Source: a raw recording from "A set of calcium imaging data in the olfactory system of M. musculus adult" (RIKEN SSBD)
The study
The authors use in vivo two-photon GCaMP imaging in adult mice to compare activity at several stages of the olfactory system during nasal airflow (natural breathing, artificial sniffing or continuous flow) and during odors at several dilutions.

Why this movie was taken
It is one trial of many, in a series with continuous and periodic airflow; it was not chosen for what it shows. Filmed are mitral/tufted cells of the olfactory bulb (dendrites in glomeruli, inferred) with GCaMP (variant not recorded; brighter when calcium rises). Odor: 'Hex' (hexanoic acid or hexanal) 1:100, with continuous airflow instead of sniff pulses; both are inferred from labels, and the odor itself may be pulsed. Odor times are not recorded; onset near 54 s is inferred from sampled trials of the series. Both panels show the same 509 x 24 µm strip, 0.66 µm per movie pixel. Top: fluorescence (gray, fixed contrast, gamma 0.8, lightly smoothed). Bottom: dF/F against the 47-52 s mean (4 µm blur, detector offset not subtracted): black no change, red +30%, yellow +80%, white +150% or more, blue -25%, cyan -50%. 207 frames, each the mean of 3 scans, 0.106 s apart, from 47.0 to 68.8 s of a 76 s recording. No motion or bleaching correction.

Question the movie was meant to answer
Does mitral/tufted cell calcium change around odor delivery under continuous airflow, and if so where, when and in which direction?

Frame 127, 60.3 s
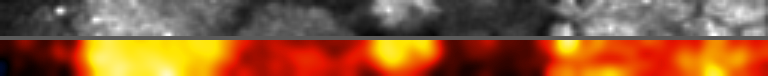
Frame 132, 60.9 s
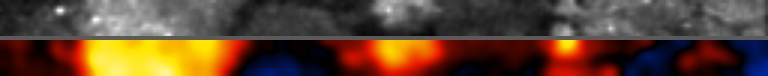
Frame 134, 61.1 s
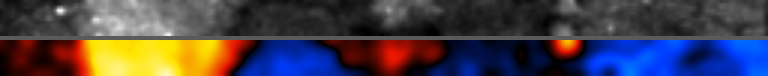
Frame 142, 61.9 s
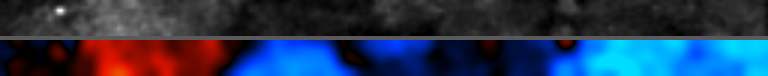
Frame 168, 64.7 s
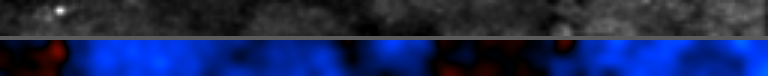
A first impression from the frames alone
After the response the resting contrast between glomeruli nearly disappears, so resting brightness probably contains much tonic calcium. Seen: within about 1.5 s of the last burst the raw fluorescence of the far-end neuropil and 60 µm glomerulus falls well below rest, and by 61.9-63.7 s the 60 µm glomerulus is hardly distinguishable from its surroundings. The brightest resting neuropil falls most (40-50%) and the initially dim glomerulus beside the patch hardly falls. The outlines return by 64.7-66 s. Inference: these tufts have high tonic calcium at rest under continuous airflow, and the odor leaves them temporarily without it. Established in other work: olfactory sensory neurons can respond to airflow pressure. A creative possibility is that odor adaptation in the same sensory axons removes an airflow-driven tonic excitation, so suppression marks glomeruli that carried it. Lingering inhibition and afterhyperpolarization remain open.

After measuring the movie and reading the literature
Resting glow of some glomeruli collapses after odor
For a few seconds after an odor ends, the calcium-indicator glow of some structures in one strip of mouse olfactory bulb drops far below its resting level while a dim neighbour hardly changes, which suggests that part of their resting glow is ongoing calcium activity.

The decisive tests, a calcium-independent reference, airflow off and sensory-axon imaging, could not be run. Everything about cause is therefore untested.

What is seen is clear. Within about a second of the last odor burst, the 60 um glomerulus and the far neuropil fall 61-72% below rest in the linearised gray image in both continuous-flow movies; in dF/F-panel units this is about 30% for the glomerulus and 36-41% for the far neuropil, since the display hides an offset. Ten of 12 regions fall in both continuous movies; the dim glomerulus does not and one soma rises. Only 5 of 12 regions, belonging to the 60 um glomerulus, one soma and the far end, fall in 4 of 4 movies. The 60 um glomerulus briefly loses its contrast and has half of it back at 64.5-65.4 s. The rest of the pattern is dimmed, not lost. In the two periodic movies G1 and the patch are above rest at that time and the far-end outline remains.

Could the data handling have made it? Each frame averages three scans of one narrow plane, not a projection in depth. Averaging and blur cannot create a fall lasting seconds. Black-point clipping exaggerates percentages and, in dF/F units, the brightness relation. The excerpt stops at 68.8 s, so full recovery is unseen. The bright spot varies by -17 to +21%, with different sign between movies, so small focus changes are likely; the neuropil falls in all four. Dark gaps fall too, probably from out-of-focus neuropil.

The likely reading is that those structures held raised calcium at rest. This is inference, made for them alone.

The airflow idea fares less well. Over small blocks, sniff modulation in the periodic movies predicts depth under continuous flow beyond brightness (partial rho 0.46-0.52), and this survives omission of any one structure. But the unadjusted relation is 0.31-0.41 with null p 0.06-0.10 at low offset, and over five separate structures it ranges from -0.10 to 0.70 with offset. The odor response predicts depth too at the larger offset. After odor the 60 um glomerulus still follows sniffs at 40-57% and fully by 64.6 s while its mean is 23-24% down; G1 loses 85-88% of its modulation, as adaptation predicts. Adaptation, afterhyperpolarisation, inhibition and an unrecorded flow change remain open.

The source paper could not be read. The nearest paper opened, PMC13116878, already shows glomerulus-specific resting calcium partly driven by airflow, and PMC8059884 shows M/T suppression with falling glutamate. What is left is the seconds-long post-odor loss of resting contrast, in one strip, apparently one animal, four trials.

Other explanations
1. Afterhyperpolarisation of M/T cells (main cause 30-35%). For: follows strong bursts, slow recovery. Against: patch and x=570 soma respond most in fractional terms yet fall less or not at all; weakened because both look still odor driven (sniff-locked signal 2-5 times pre-odor in periodic trials). No voltage data.
2. Lateral or local inhibition (25-30%). For: 60 um and far end dip while G1 is still above rest (until 62.4 s). Against: suppression outlasts that. No interneuron data.
3. Airflow changed at odor offset in the continuous trials (10-15%). Against: sniff locking continues in periodic trials. No flow trace, so open.
4. Focus, motion, bleaching, gain (under 5% as main cause). Against: in-plane shifts at most about 1 px, baseline slopes mostly within about 1%/s (+1.4%/s in the dim glomerulus of 30), dim glomerulus unchanged, recovery. Against my reading: the bright spot is not constant (+21, -6, -17, +4% in 29-32, all outside the baseline windows), and its width changes, so small axial shifts probably occur; their sign differs between movies whereas the neuropil fall does not.
5. Blood-volume change or indicator pH (under 5%): not tested; size, speed and regional pattern make them unlikely as the main cause.
6. Expression alone (under 5%): cannot explain a reversible contrast loss.

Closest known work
PMC13116878 (opened, passages read), the nearest: awake-mouse ratiometric imaging. Same: glomerulus-specific resting calcium, reduced by TTX and nostril plugging, partly airflow driven. Differs: mixed cell types, no seconds-scale post-odor collapse in the passages read. Left as new: the post-odor loss of resting contrast as a sign of that tone, in one strip.
PMC8059884 (opened, passages read): M/T calcium suppression, nearly always with a glutamate fall; its suppression window ends 0.5 s after odor offset. Differs: no link to resting contrast or continuous airflow in the passages read.
PMC11908152 (opened, passages read): M/T glomeruli suppressed during odor as concentration rises; no post-odor contrast.
PMC7378796 (opened, passages read): sniff-locked sensory and M/T calcium; no post-odor undershoot in the passages read.
PMC4463813 (not opened, abstract): mitral afterhyperpolarisation has intrinsic and dendrodendritic parts.

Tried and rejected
Focus, drift, bleaching and gain as main cause; small axial shifts are not excluded. Display offset as sole cause: fall stays under dark subtraction and in dF/F units. Depth set simply by resting brightness: loose. Complete loss of airflow responses after odor: rejected for the 60 um and far regions, near true only in G1. Loss of structure: a dim copy remains. Region-level airflow correlation as strong evidence: withdrawn, because it depends on the offset. Full repetition in periodic movies: withdrawn, since G1 and patch rise and far-end contrast stays.

